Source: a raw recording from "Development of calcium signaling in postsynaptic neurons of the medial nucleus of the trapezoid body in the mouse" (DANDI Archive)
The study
The MNTB is an auditory brainstem relay of glycinergic neurons, each driven by a giant glutamatergic synapse, the calyx of Held. The authors imaged calcium in brainstem slices from mice aged one day to three weeks, spanning hearing onset (about day 12), while giving receptor agonists or trains of electrical stimuli.

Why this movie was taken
It is one of many recordings made to compare calcium signalling across ages; nobody chose it for what it shows. A mouse MNTB slice, probably postnatal day 14 (one record says 21), was stimulated electrically, probably at 50 Hz (named 10 Hz when acquired). Widefield GCaMP fluorescence brightens as calcium rises. Left: fluorescence, not corrected for bleaching. Right: dF/F against each pixel's running 40 s median after linear detrending (dark grey no change, black -1.6%, white +4.9%), so slow changes are suppressed. Paired light and dark edges there suggest tissue movement; bands or uniform shifts may be optical. Motion was not corrected. The clip runs 0 to 178.5 s in 90 frames, about 2 s apart (every second raw frame, 4x4 binned). Stimulus times and spatial scale are not recorded.

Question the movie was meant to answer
Does calcium in MNTB neurons change during electrical stimulation at this age, and if so, in which cells, when and for how long?

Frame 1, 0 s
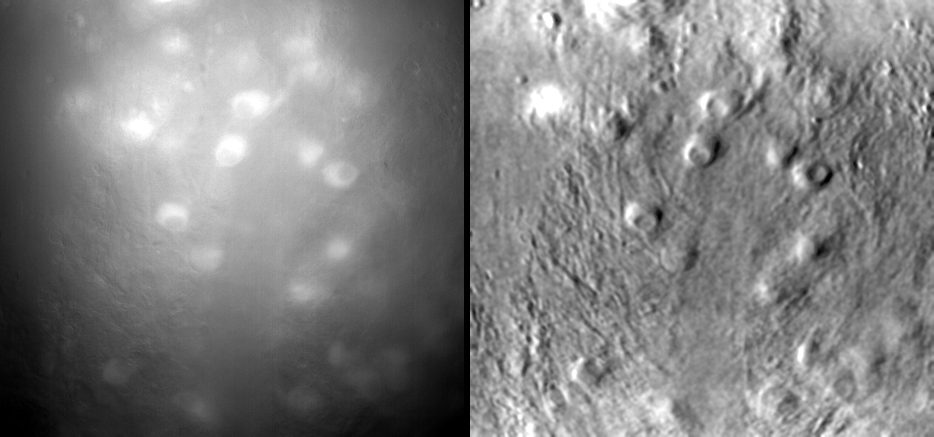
The MNTB principal neurons here are round, glycinergic relay cells. Each is normally driven by one calyx of Held, whose glutamate opens AMPA receptors, and NMDA receptors while these persist in development, so the cell fires and inverts excitation into inhibition for its targets. Calcium can enter through voltage-gated channels and glutamate receptors, while stores may add to it and buffers, pumps and mitochondria clear it. The electrical train asks whether that load outruns clearance near or after hearing onset; GCaMP reports slow accumulation better than single spikes.

About fifteen to twenty somata stand out from diffuse neuropil and out-of-focus fluorescence. Several have a bright rim around a dimmer centre, probably cytoplasmic GCaMP excluded from the nucleus. Their brightness alone cannot give resting calcium, because expression and depth also differ.

Most of these neurons show no clear calcium rise: their paired light and dark edges, shared with the surrounding fibres, indicate that the tissue sits slightly displaced from its later position. One dim, blurred soma differs, with a compact dF/F increase and no dark partner. It probably has elevated calcium, either spontaneous or left from earlier activity, although a focus shift remains possible. Nothing yet shows that stimulation has begun.

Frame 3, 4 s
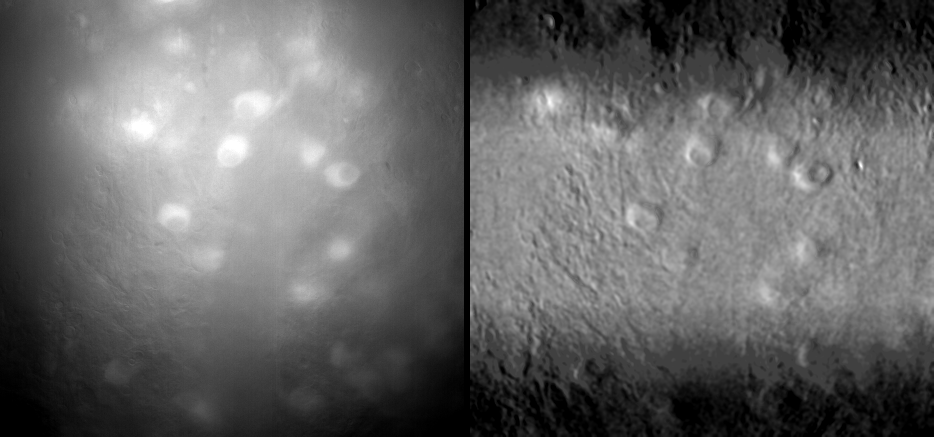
The MNTB neurons still show no shared calcium response that could be assigned to a stimulus train. The broad rise at 4 s crosses somata, fibres and neuropil alike as a straight-edged band, with the tissue on either side falling. Calyx-driven calcium entry should instead pick out individual cell bodies, so this is almost certainly a change in illumination or camera exposure.

The dim, blurred soma noted earlier is the one clear candidate for a real change. Once displacement is allowed for, it falls from about 5% brighter than its surroundings at 0 s to just under 4% at 4 s, and it is still plain against the raised band. This fits calcium being cleared over seconds by pumps, exchangers and mitochondria after activity that preceded the recording, with slow GCaMP unbinding prolonging the decline. A cell slipping out of focus should spread as it dims, but this one keeps its width; the settling slice is therefore a weaker explanation, although loss of indicator from a damaged cell is also possible.

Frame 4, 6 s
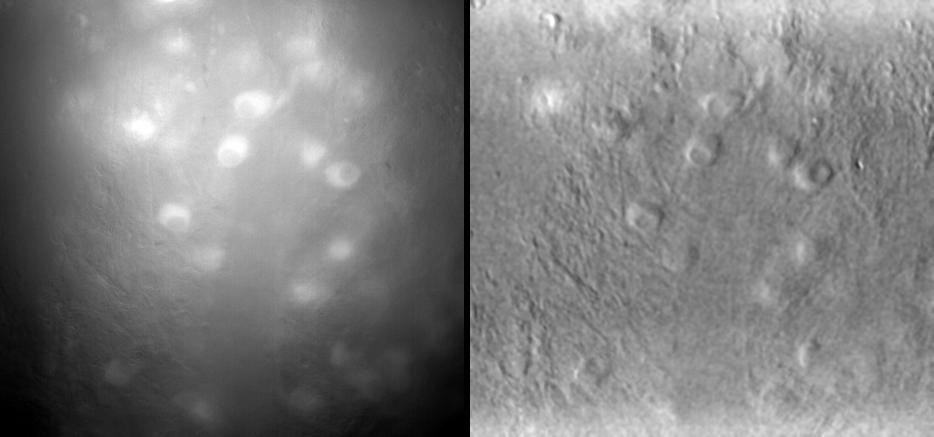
The MNTB neurons still show no calcium response to a train. Between 4 and 6 s the broad band inverts: tissue at the outer edges rises while the centre falls slightly, somata and neuropil together. No calcium process would reverse across cell boundaries like this, so the inversion supports the earlier optical reading. Beneath it, the sharply focused neurons keep a light edge on one side and a dark edge on the other, so the slice is still displaced from its later position.

The dim soma at the edge of the group goes on fading, to about 3% above its surroundings at 6 s, again without spreading. A few other blurred somata look slightly light, but once the tissue is aligned their own brightness barely changes between 4 and 6 s, so they are mostly displaced rather than active. One cell losing signal alone is easier to explain by falling calcium, or by loss of indicator, than by the whole slice refocusing. A stimulus response would need a fresh onset inside cell bodies, which is not seen here.

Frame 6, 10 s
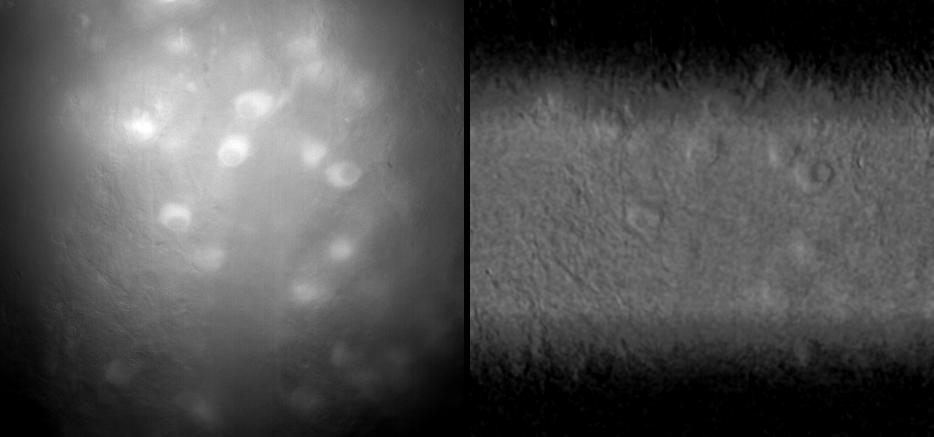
The MNTB neurons still show no fresh calcium rise between 6 and 10 s, so nothing here marks a train arriving. Their somata dim by about 2% in raw fluorescence together with the neuropil, as photobleaching would do. The large dF/F fall beside the central band takes in cells, fibres and neuropil together, too broad and too straight-edged for synaptic calcium entry; it is almost certainly optical, and it pushes the outer tissue below the display range, where a small response could be missed.

Within the central tissue, the light and dark edges of the ring-shaped somata weaken through 8 and 10 s as the slice drifts slowly toward its later position. The dim soma at the edge of the group falls faster than any neighbour, from about 3% to 2% above its surroundings. Its blurred outline keeps the same width while it dims, so refocusing does not explain the loss; clearance of calcium by pumps and exchangers is the more likely cause, with leakage of indicator from an unhealthy cell as an alternative.

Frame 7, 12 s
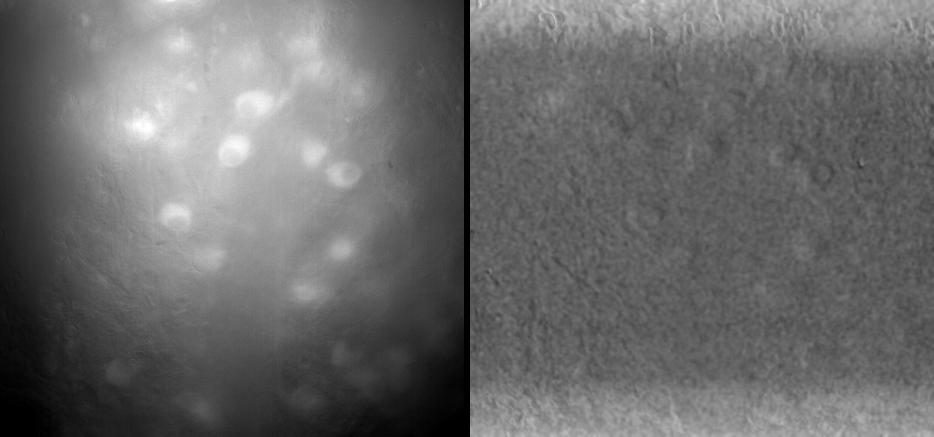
The MNTB neurons remain without a detectable calcium response at 12 s: no soma brightens afresh, and raw fluorescence in cells and neuropil drops slightly together. The optical band inverts again, so the outer tissue that was below the display range at 10 s is now readable, and no cell-shaped rise appears there. A small response between these samples could still have been missed.

The dim soma that began bright has fallen to about 1.5% above its surroundings, extending its smooth decline. One sharply focused neuron keeps a dark ring where its cytoplasm surrounds the nucleus, weaker than at 10 s. Once the tissue is aligned, that neuron's whole soma hardly changes between 10 and 12 s, so the ring is better explained by the small remaining displacement or focus difference than by low cytoplasmic calcium.

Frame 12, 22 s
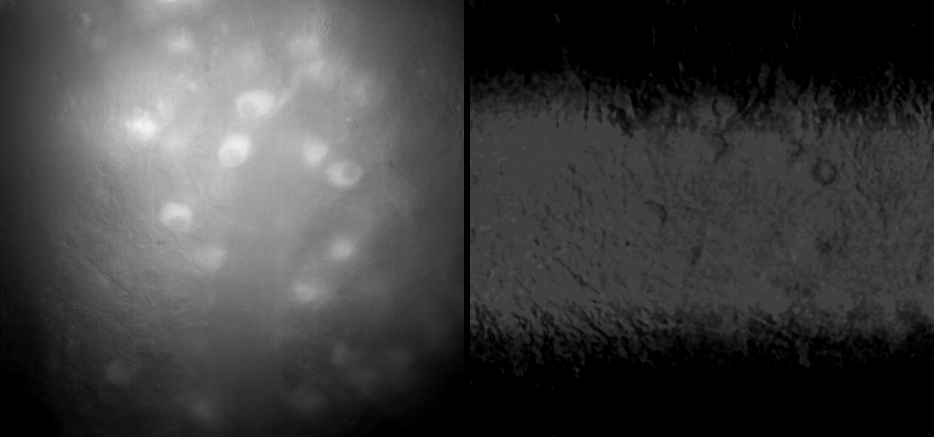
The MNTB neurons still show no calcium response: between 12 and 22 s no soma brightens afresh, and cells and neuropil lose about 2% of their raw fluorescence together, probably by bleaching. A response to calyx input should have raised calcium in cell bodies. The one clear cellular change is the dim soma's continued decline, to less than 0.5% above its surroundings by 22 s. It has lost half its excess roughly every 8 s since the start, a smooth course compatible with slow calcium clearance, and no other soma loses nearly as much.

The ring-shaped neuron's dark cytoplasmic rim fades at 14 s, then sharpens from 16 s onward, and neighbouring somata and a fibre-like strand darken as thin crescents. The slice itself only continues its slow drift, without a new displacement. These arcs stand out because the surrounding tissue has come to sit exactly at its running median, so they need not mean a fall in cytoplasmic calcium.

The outer tissue falls below range by 22 s, again optically, hiding cells there. The flat central tissue is not proof of quiet, because a running median pulls slow drifts toward zero.

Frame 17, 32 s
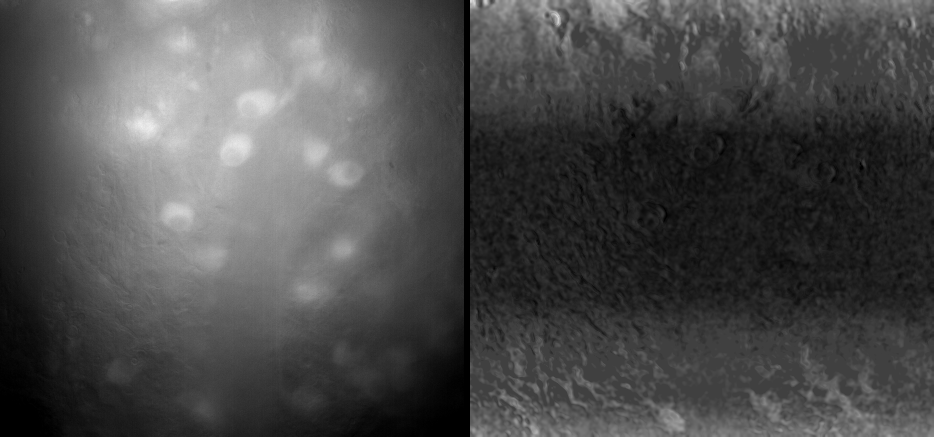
The MNTB neurons still show no convincing calcium response. At 24 s ring-shaped somata suddenly display a light crescent on one side and a dark one opposite, and the fibre texture gains paired edges, but the tissue does not step between 22 and 24 s: its position is the same to within a few hundredths of a soma width. Instead cells and neuropil dim together by about 1.5%, so the tissue leaves its running-median level and a displacement already present becomes visible. The slow drift begun at the start continues, by about 3% of a soma width to 32 s, and the crescents soften as it does.

The dim soma that had been fading becomes indistinguishable from its surroundings by about 28 s and does not recover. If its calcium had been raised, it has now cleared.

At 32 s the outer tissue becomes lighter while the centre stays dark, across cell boundaries and so optical. One dim soma in the outer tissue stands out as a compact light patch, but fibre-like strands beside it lighten too. A calcium rise there is possible but unproven from one sample, since that tissue was mostly below range just before.

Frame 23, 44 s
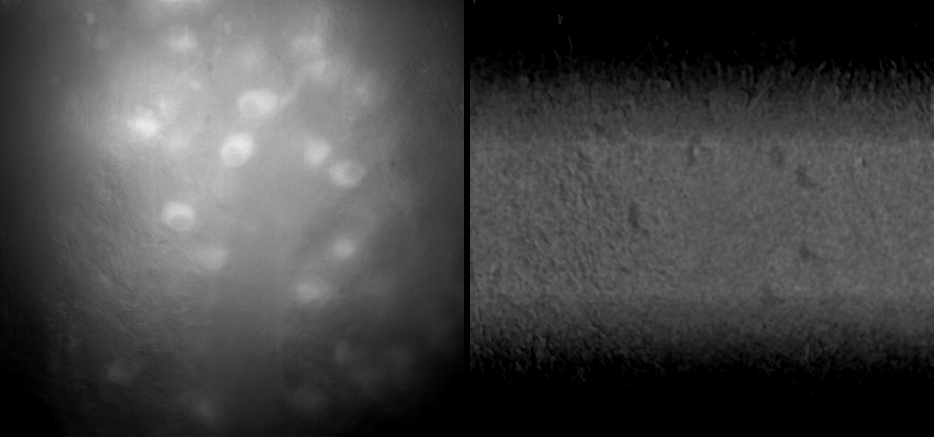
The MNTB neurons still show no shared calcium rise. Dark patches develop from 36 s along the same flank of several somata, deepen to about 40 s and weaken by 44 s, while opposite rims are lighter in some. Falling calcium should follow each cell's cytoplasm, so a common direction across separate neurons points to tissue position. The slice makes no new move here: its slow drift since the start carries on to about 40 s and then stops, having carried the somata just past the position that the running median treats as baseline.

One ring-shaped neuron briefly differs: its rim lightens almost all round at 34-38 s, then fades to a partial arc by 42 s. A small cytoplasmic calcium rise could do this, but the rim is thin, a dark patch grows beside it, and the aligned soma shows no matching gain over its surroundings, so the crossing of its median position is the likelier cause.

The dim outer soma from 32 s gains no support: its surroundings are mostly below range, and when readable at 40 s they lighten broadly, without a clear cell-specific rise.

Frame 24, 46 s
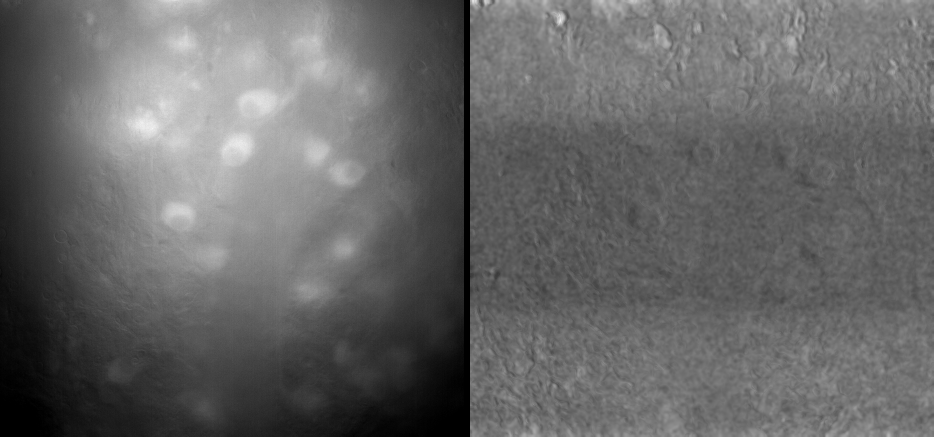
The MNTB neurons still show no calcium response between 44 and 46 s. Within the central tissue, the dark flank patches on several somata fade further and no cell body brightens in their place. The slice is almost motionless in these seconds, so the patches fade because cells and neuropil brighten slightly together and the running median shifts, not because the tissue has moved back. One ring-shaped neuron keeps only a faint rim, as expected if its cytoplasmic calcium is steady.

The outer tissue comes back into range as the band inverts again, with somata, fibres and neuropil lightening together, which is optical. Two or three compact light patches there lie at or near dim somata. Calcium entry could produce such patches, but dark edges border them and the surrounding fibre texture carries similar pairs, so tissue position is likelier. Because this tissue was below range at 44 s, their onset cannot be timed, and they are weak evidence for a train.

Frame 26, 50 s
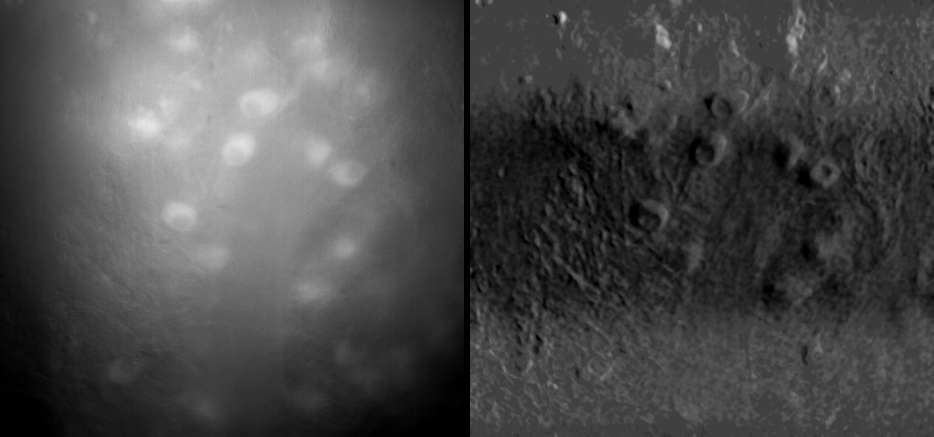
The MNTB neurons are shifted by the first abrupt movement since the opening seconds, about 3% of a soma width between 48 and 50 s, and still give no clear calcium response. Faint light arcs appear on a few somata at 48 s, together with fine fibre-like strands. By 50 s several ring-shaped neurons carry a light crescent on one flank and a dark one opposite, in a roughly common direction, and the fibre texture gains matching edges. Calcium entering through synaptic or voltage-gated channels would fill each neuron's cytoplasm without shifting the fibres, so tissue movement explains most of this.

One ring-shaped neuron is light almost all round a dark centre, and two or three blurred somata show light patches. Dark areas flank them too, and once the tissue is aligned these somata gain nothing on their surroundings, so movement with refocusing is likelier than a calcium rise. Cells and neuropil also dim together by nearly 2% as the slice moves, a broad fall that is probably optical. A train-evoked response would need these cell bodies to stay bright after the tissue returns.

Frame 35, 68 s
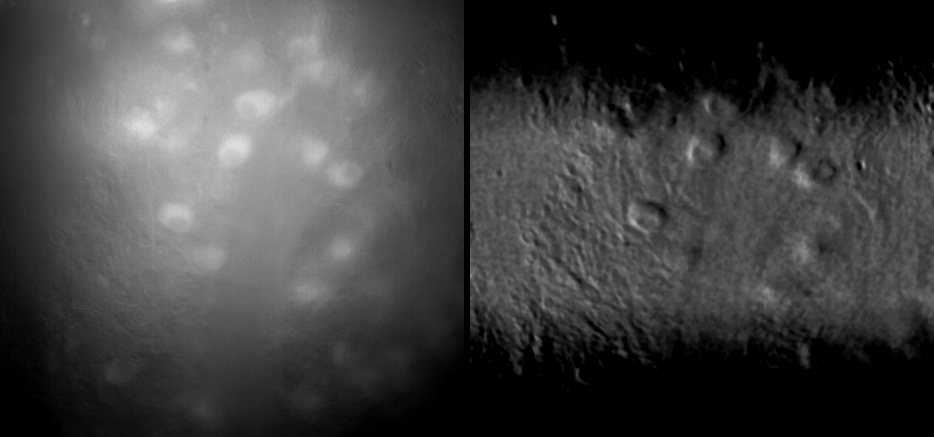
The MNTB neurons fail the test set at 50 s: their light patches do not outlast the displacement. The crescents persist through 56 s, but by 60 s the somata and fibre texture are almost flat, with only a faint arc on one ring-shaped neuron. Calcium loaded by a train could have cleared by then, but the fibre edges vanish together with the somatic signals, which favours movement. Raw fluorescence dips by about 3% at 54 s and recovers by 62 s in cells and neuropil alike, following the movement rather than any cell.

By 62 s the tissue has passed to the opposite side, and it reaches its furthest point at 66 s, about a seventh of a soma width from where it lay at 54 s. The crescents swap flanks, fibre edges reverse, and the somata themselves sit displaced in raw fluorescence. The neuron that was light all round at 50 s now has a dark rim, and one blurred soma goes from light to dark, so both earlier rises were positional or focal. Other blurred somata lighten, but after alignment none gains more than about 0.4% on its surroundings. The outer tissue leaves range again by 68 s, optically, so its cells cannot be judged.

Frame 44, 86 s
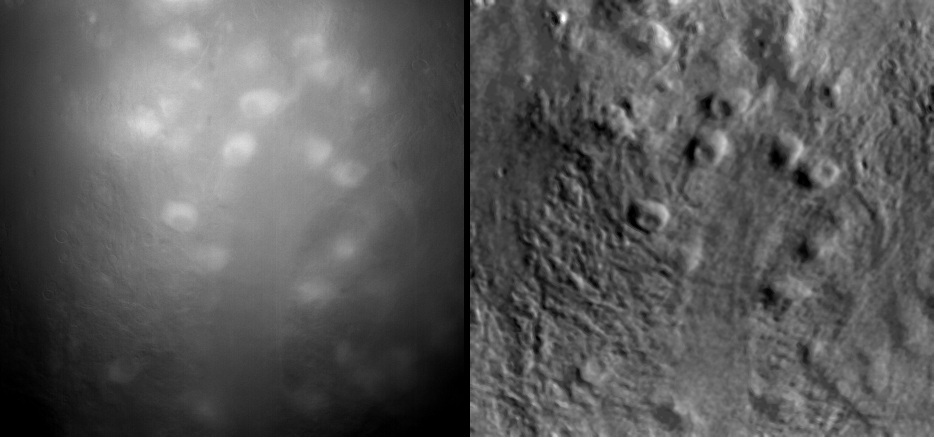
The MNTB neurons still show no clear calcium response; they move back through their usual position and then past it. Crescents and fibre edges fade by 72 s and are nearly gone at 74 s. From 76 s they return with flanks swapped and strengthen through 80 and 84 s. The return slows between 76 and 82 s, then a second, quicker shift carries the somata further by 86 s. Calcium entry cannot carry cells and fibres the same way together, so this is tissue movement.

The blurred somata left in doubt at 68 s now look positional: their light patches give way to dark ones with light beside them. One ring-shaped neuron turns from a dark rim to a light one, probably refocusing.

From 82 s raw fluorescence starts to climb, by over 1% at 86 s. It climbs in somata and neuropil alike and in proportion to local brightness, as stronger illumination would do; a train should raise the cell bodies above their surroundings, and none rises so. Diffuse calcium in the calyces and neuropil cannot be ruled out, but the climb coincides with the quicker shift, so an optical or movement-related cause is likelier.

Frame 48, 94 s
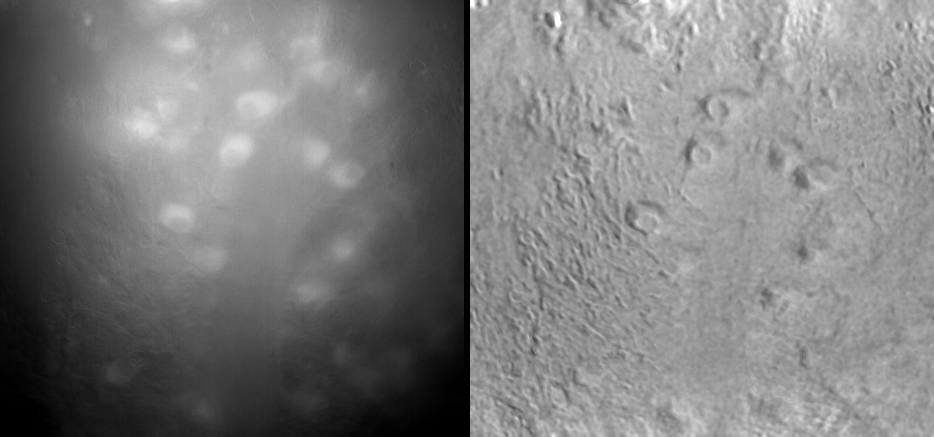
The MNTB neurons still show no clear calcium response; they relax from the displacement that peaked near 86 s. Their paired crescents weaken steadily through 88-92 s, with the light flanks fading along with the dark ones. The larger change comes between 92 and 94 s, when the somata move part of the way back in raw fluorescence and the fibre edges become finer.

The shared brightening continues across the centre and at 94 s reaches about 2.5% above its level at 82 s. Somata and neuropil rise by the same proportion, so their contrast hardly changes; this does not look like calcium entering cell bodies, and illumination or movement is the likelier cause, although diffuse neuropil calcium is not excluded.

At 94 s three or so ring-shaped neurons carry a thin light ring inside a darker outer flank. A calcium rise should fill the cytoplasm out to the membrane, so displacement combined with focus on the rim around the nucleus is likelier. The blurred somata keep weak dark patches. The outer tissue drops out of range at 92 s and lightens abruptly at 94 s, matching the earlier optical swings, and no soma clearly rises above its surroundings.

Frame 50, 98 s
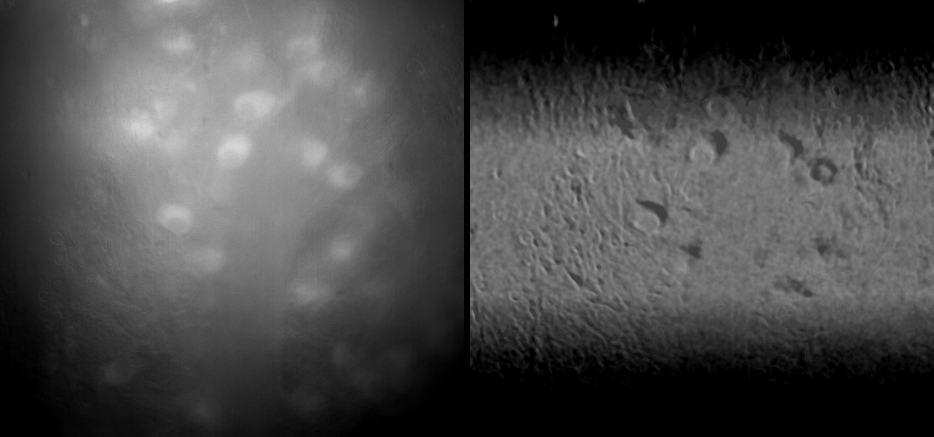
The MNTB neurons are carried past their usual position and on to the other side, again without a clear calcium response. They travel about 6% of a soma width between 94 and 98 s. At 94 s their dark crescents lie on one flank; at 96 s several somata have both this fading crescent and a new one opposite, and by 98 s only the new one is strong. The somata shift to match in raw fluorescence without brightening, so tissue movement explains the swap.

The thin light rings noted at 94 s persist at 96 s, then become paler discs or arcs opposite the dark crescents in two neurons. This weakens the case for a perinuclear calcium rise. One neighbour's light patch gives way to a dark ring around a lighter centre, more likely displacement or refocusing than a cytoplasmic calcium fall.

The shared brightening has turned: cells and neuropil lose about 2% together from 94 to 98 s, though the centre still stands above its running median. The crescents sit near the no-change level, so they need not mean calcium loss. The outer tissue drops below range again, hiding its cells.

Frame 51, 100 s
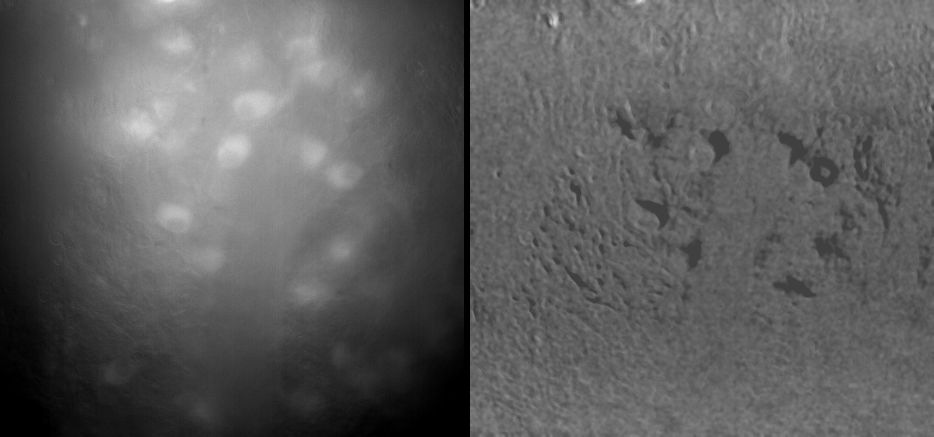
The MNTB neurons are carried a little further in the same direction at 100 s and still show no clear calcium response. The dark crescents remain on the same flanks as at 98 s, and the somata move with the tissue in raw fluorescence without brightening. The paler discs beside the crescents fade, so the small perinuclear rise considered at 94 s gains no support.

The dark patches broaden, and one neuron keeps a thicker dark ring around a small lighter centre. This need not be falling cytoplasmic calcium: the shared brightness across the centre has dropped further, so more of each shifted or defocused soma now reads as no change.

The outer tissue returns to range as cells and neuropil lighten together, again optically. Two compact light spots stand out there, one at a soma cut off by the field edge. Local calcium could have risen, but displacement could equally brighten them, and one was already faintly visible at 98 s, so neither dates a train.

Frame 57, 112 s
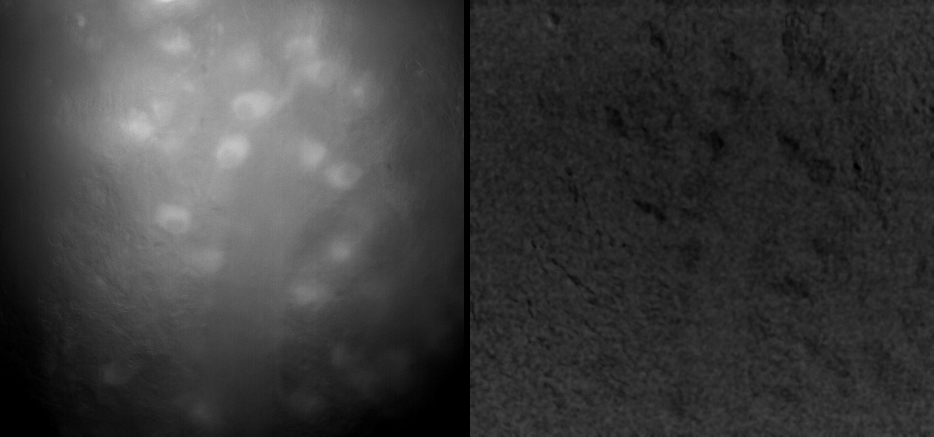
The MNTB neurons still show no detectable calcium response between 100 and 112 s. Their somata drift only slightly further as the movement begun after 86 s comes to rest, and no cell body brightens afresh in dF/F. Raw fluorescence keeps falling, by about 3%, in somata and neuropil together, so it reports bleaching or illumination rather than calcium clearance from particular cells. The somatic patches broaden at 102 s, then merge by 104-106 s into a flat central area at the no-change level. A few pale arcs and discs remain on somata, but they weaken by 108 s rather than growing as calcium accumulating during a train should. This flatness is not evidence of quiet neurons, because the running median can absorb slow signals.

From 110 s, and more clearly at 112 s, dark patches reappear on several somata along much the same flanks as at 100 s, with thin dark fibre edges. The shared direction favours the displacement still present over falling cytoplasmic calcium. The neuropil and somata also darken together across the field at 112 s; calcium clearance is unlikely to be so uniform, so this is probably optical.

